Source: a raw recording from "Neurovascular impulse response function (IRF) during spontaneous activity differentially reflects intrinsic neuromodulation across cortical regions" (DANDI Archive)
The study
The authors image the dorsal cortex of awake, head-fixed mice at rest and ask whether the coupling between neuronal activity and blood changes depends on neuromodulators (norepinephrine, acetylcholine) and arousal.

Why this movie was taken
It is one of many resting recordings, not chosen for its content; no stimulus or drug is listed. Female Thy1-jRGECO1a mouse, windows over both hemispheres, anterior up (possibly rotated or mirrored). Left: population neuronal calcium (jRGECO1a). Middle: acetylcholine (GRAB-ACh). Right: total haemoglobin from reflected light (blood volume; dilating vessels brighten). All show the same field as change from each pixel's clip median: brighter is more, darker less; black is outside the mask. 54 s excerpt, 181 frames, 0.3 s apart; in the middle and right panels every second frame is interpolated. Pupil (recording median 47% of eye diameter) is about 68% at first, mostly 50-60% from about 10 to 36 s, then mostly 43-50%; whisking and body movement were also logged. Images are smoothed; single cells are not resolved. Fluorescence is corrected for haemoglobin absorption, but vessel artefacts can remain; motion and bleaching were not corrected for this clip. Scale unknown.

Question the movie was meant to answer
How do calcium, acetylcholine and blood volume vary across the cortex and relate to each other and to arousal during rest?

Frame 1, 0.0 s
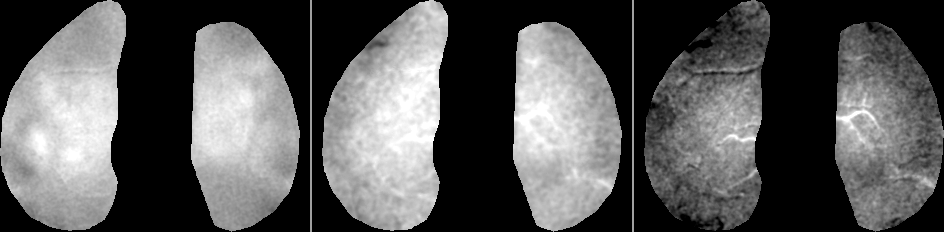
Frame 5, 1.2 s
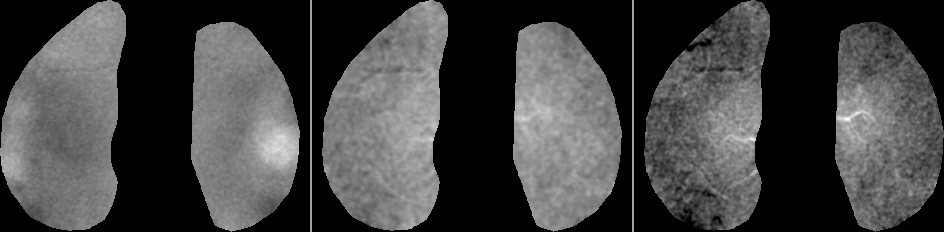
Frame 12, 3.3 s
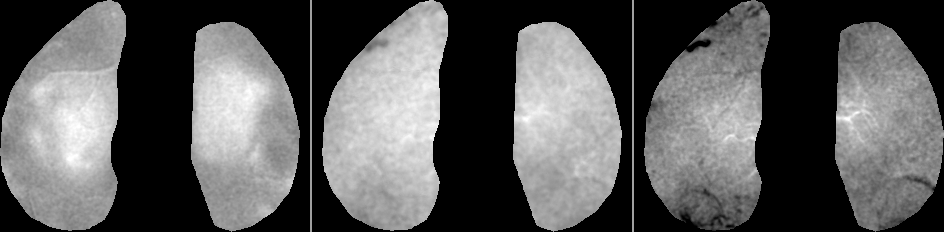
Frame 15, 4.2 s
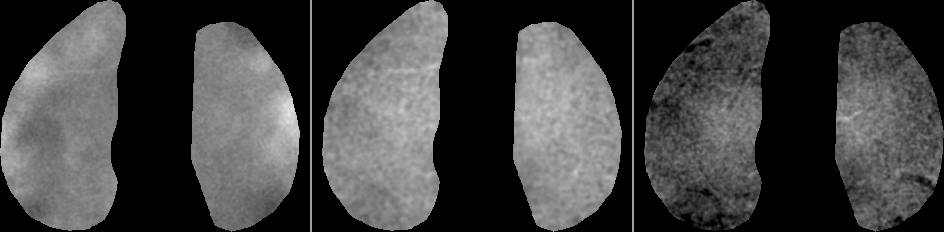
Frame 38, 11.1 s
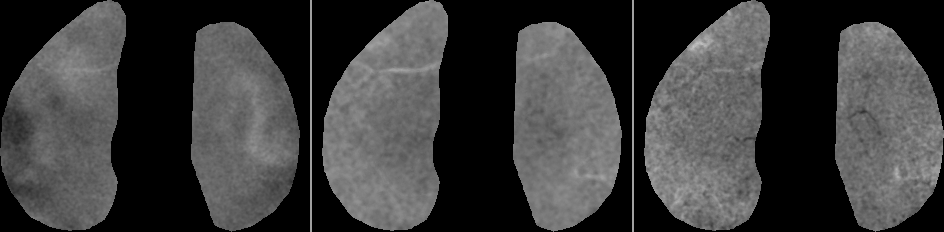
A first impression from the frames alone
A repeated handoff from central to lateral cortex, tied to whisking and cortex-wide acetylcholine. Frames: broad bilateral central bursts repeatedly collapse and lateral foci follow, while acetylcholine rises broadly with the central phase and ignores the foci. The notes report that calcium and acetylcholine follow logged whisking (r about 0.7 in 2 s bins) but not body movement. Inference: this could be a stereotyped sequence from motor command or arousal to sensory return, or an intrinsic cortical wave to which whisking and cholinergic neurons are also entrained. The background does not predict this fixed order.

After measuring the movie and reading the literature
Side cortex lags the middle, loosely
In two recordings of one resting mouse, activity along the sides of the cortex lagged bursts in its middle by about half a second on average, but only 11 of 18 bursts in this clip showed that order and three other mice showed no clear lag.

The handoff is not a fixed order. In this movie the lateral peak follows the central peak in 11 of 18 bursts, coincides in 2 and precedes in 5 (p=0.21), and no other movie does better. Focal lateral spots are no more marked after bursts than by chance (p=0.78), and lateral signal is highest during the bursts themselves.

What remains is a lag on average. Lateral calcium is skewed to later times than central calcium, peaking near +0.6 s, beyond zero-lag surrogates at three detrending windows and after removing a crude motion proxy (p=0.001), and after regressing local haemoglobin and acetylcholine (p=0.002). Burst-end averages show bilateral lateral rims at 0.3-0.9 s while the centre dims. A second recording of the same mouse shows the lag (p=0.001-0.004), but not after that regression (p=0.22). Three other mice do not show it (p=0.09-0.39), though two keep a raised lateral level after bursts. So the claim covers one mouse. Anterior-medial cortex also lags slightly there.

The link to whisking and acetylcholine is real and expected. Central calcium (r 0.74-0.80) and acetylcholine (r 0.70-0.74) follow whisking in 5 of 5 GRAB-ACh movies, each at the smallest p that 27 bins allow (0.04). Here 15 of 20 bursts fall in above-median whisking bins, 3 below. Independence from body movement fails in two of five movies. Whisking-following cholinergic axons (PMC10238096) and calcium-acetylcholine correlation at rest (PMC11177117) are published.

I first read the pixels as foci building before bursts. That reading fails: the higher local contrast comes from a darker surround, not brighter foci, in this movie.

Best explanation (inferred, 0.6): whisking/arousal bouts drive medial sensorimotor cortex and acetylcholine together, and lateral cortex joins with a loose, animal-specific delay plus its own activity. Cause is untested: sensory return and an intrinsic wave both need full-rate whisking, atlas registration and the interventions the first reader listed. Part of the lag may be residual haemodynamics, since lateral haemoglobin peaks at a similar time. Averaging variable events and choosing frames make it look more orderly than it is.

The nearest paper opened, PMC10592480, describes state-dependent cortical patterns in this mouse line but, in the passages read, no such lag. The source paper was not available; its record does not mention the sequence.

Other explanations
1) Sensory return (reafference) after whisking. For: lateral location; average delay. Against: 0.3-0.9 s is long for reafference (general knowledge); order in only 11/18 bursts. Needs full-rate whisking and nerve block: not possible here. 0.12.
2) Intrinsic medial-to-lateral wave. For: past central predicts lateral (Granger F 12.6-17.1) and not the reverse (F 1.3-2.3) in 730; significant in 9 of 10 hemispheres. Against: Granger favours the less noisy region; phase test null in three mice; no travelling front visible at 0.3 s. 0.10.
3) Haemodynamic or motion contamination at the margin. For: lateral HbT and ACh also peak at +0.3 to +0.6 s after burst ends; regression halves or more the lag (0.36 to 0.21; 0.24 to 0.09). Against: lag survives in 730 and survives the motion proxy in both recordings; the proxy is crude. 0.15.
4) Selected frames plus chance. Explains the claim of a fixed order; not the mean lag (p=0.001). 0.03 for the whole.

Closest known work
Nearest opened: PMC10592480 (passages): Thy1-jRGECO1a widefield imaging. Same: state-dependent, bilateral spatial patterns; sensory hindpaw activation in locomotion; anterior-lateral frontal fluctuations at rest. Differs: locomotion epochs and 10 s windows; no central-to-lateral lag in passages read. Left as new: only the average 0.6 s lag, in one mouse.
PMC10238096 (passages): cholinergic axons follow whisking, broadly synchronised across dorsal cortex; covers the ACh-whisking part, no calcium sequence.
PMC11177117 (passages): jRGECO1a with GRAB-ACh3.0, calcium and ACh highly correlated at rest; covers the coupling part.
PMC13326863 (passages): whisking events and auditory cortex; no such sequence found.
PMC10860602 (passages): inputs behind whisking activity in barrel cortex; no mesoscale sequence.
PMC11136495 (passages): dorsal and lateral two-photon imaging, whisk and walk ensembles; no such sequence found.
PMC5105162 (abstract only): cholinergic and noradrenergic axons and pupil.
Lohani et al. 2022 (cited inside a check, not retrieved): a lead only.

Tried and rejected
Rejected on re-check: that foci are commoner before bursts and suppressed in them. The contrast excess appeared in 730, 729, 745 and 754 (726 p=0.07), but in 730, 729 and 726 peak lateral level is no higher before than after bursts, it is highest during bursts in all five, and the surround is darker before bursts in all five. Only 754 has higher maximum level before bursts (p=0.006). Pre-onset contrast was also at chance in 726 (p=0.34) and 745 (p=0.23), and lateral level before onset is low in 730 (p(high)=0.988).
Pooled lateral rise at burst end: p=0.067, 0.019, 0.125, 0.375 across thresholds, 37/56 events at best; not robust. Anterior-medial cortex also showed lag asymmetry in 730 (0.10, p=0.028) and 729 (0.12, p=0.016), so the delay is not strictly lateral.
ACh is not in phase everywhere: in 726 it peaks at +0.9 s.
Granger tests not used as decisive. Whisking-onset alignment impossible (2 s bins). ACh and HbT timing limited: every second frame is interpolated.
Could processing produce it? Median subtraction, smoothing and scaling act equally at all times and cannot by themselves add a lag; calcium frames are not interpolated. Event averaging smears variable timing into an apparent sequence, and the excerpt (54 s) and the reader's chosen frames favour it; haemoglobin correction at the margin could add part.
Searches for a published sequence found none.

